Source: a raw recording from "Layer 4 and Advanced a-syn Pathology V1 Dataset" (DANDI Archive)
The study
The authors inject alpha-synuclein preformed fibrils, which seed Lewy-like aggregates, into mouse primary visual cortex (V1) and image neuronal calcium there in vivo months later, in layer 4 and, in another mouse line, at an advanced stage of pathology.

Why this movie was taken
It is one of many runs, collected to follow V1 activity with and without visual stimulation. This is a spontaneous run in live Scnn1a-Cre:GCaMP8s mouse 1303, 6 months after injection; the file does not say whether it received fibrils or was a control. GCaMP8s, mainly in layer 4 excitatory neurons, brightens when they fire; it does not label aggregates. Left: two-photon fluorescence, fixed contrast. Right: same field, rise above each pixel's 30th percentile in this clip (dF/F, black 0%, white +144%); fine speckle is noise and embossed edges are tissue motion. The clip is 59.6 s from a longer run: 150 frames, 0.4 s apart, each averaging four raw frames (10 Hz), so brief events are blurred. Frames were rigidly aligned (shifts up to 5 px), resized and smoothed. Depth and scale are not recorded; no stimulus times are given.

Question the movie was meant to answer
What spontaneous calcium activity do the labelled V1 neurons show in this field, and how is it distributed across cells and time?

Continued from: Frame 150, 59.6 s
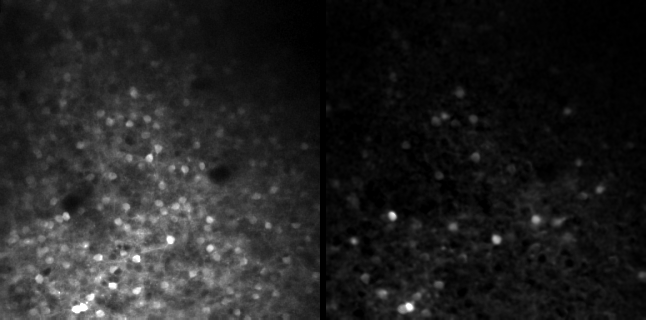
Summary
Layer 4 excitatory neurons normally relay thalamic input and excite one another while inhibitory cells restrain them. Spikes admit calcium, which GCaMP8s reports, and pumps and exchangers then clear it. Here, without known stimulus times, firing passed among a changing minority of neurons while the network as a whole waxed and waned. Activity was fuller during about 0–7, 16–25 and 39–45 s, with neuropil peaks near 2.0, 22.0 and 43 s, and sparser between; a modest shared rise also came near 11.2 s. A few lower-left cells were active at 0.0 s, and scattered neurons took over by 4.4 s. One mid-field neuron fired strongly around 14.8–20.0 s, was weak by 23.6 s, then began a second episode that lasted until after 43.2 s. Long episodes at lower left, lower right and the lower edge overlapped between 17 and 25 s. The mid-field neuron's left partner was strong from about 29.2 s, peaked near 34–35 s and was fading by 40.0 s. Separated cells rose together near 37.2 and 43.2 s; most cleared within seconds, but one of the 37.2 s group stayed active to about 44 s. Sparse firing followed, a neuron below the left vessel and two lower-left-edge cells were strong by 56.8 s, and more cells joined at 58.8–59.2 s. Several plateaus probably required repeated spikes.

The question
The movie largely answers it for this minute. Spontaneous activity is sparse across cells and staggered in time: of roughly 135 cells that were ever active, between about 2 and 20 stood clearly above their surroundings at any moment. Episodes last from about a second to more than ten, and close neighbours often diverge, most clearly at 38.0–40.0 s. Yet cells are active together more than independent timing would give. The number of active cells rises and falls with the neuropil, while measured in-plane tissue motion does not. Resting somata swing less than the neuropil, so they turn into dark holes when it brightens and faint spots when it dims; a uniform brightness change would not do this. Focus shifts were not measured and may still shape brief surges. Neuropil modulation that is coherent over at least 200 µm, while cells share it only weakly, is known in layer 2/3 of mouse V1 (PMC5519560). Distribution across the whole field is less certain, because the dim far corner may be poorly labelled or out of focus. Frame averaging hides spike timing, and one clip cannot reveal treatment or pathology.

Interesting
First, the mid-field neuron strong at 16.0 s is in the same place as the cell strong at 34.0 and 40.0 s, so it is very probably one cell. Repeated long episodes could reflect recurrent drive, unusual excitability or slow calcium handling. In another fibril model, layer 2/3 neurons of somatosensory cortex showed more spontaneous activity and synchrony nine months after striatal injection (PMC8643497), but this mouse's treatment is unknown. I am fairly sure of the recurrence, unsure of the cause. Targeted electrical recording with calcium imaging, in known fibril and control mice, would test it.

Second, some lower mid-field somata stay bright throughout with little dF/F change. They could have high indicator levels, raised resting calcium or near-constant firing, which a within-clip baseline would hide. The brightness is clear, its meaning is not. Lifetime-based calcium imaging and longer recordings could separate these.

Third, the slow swings joined the active cells and the neuropil. A similar link between active-cell number and field brightness appears in another run of this mouse and in two other mice of unrecorded treatment, so it is no sign of pathology by itself. Arousal-linked input is a plausible cause, with moderate confidence in the swings and low confidence in the cause. Pupil and running measurements with a calcium-insensitive structural channel would test it.

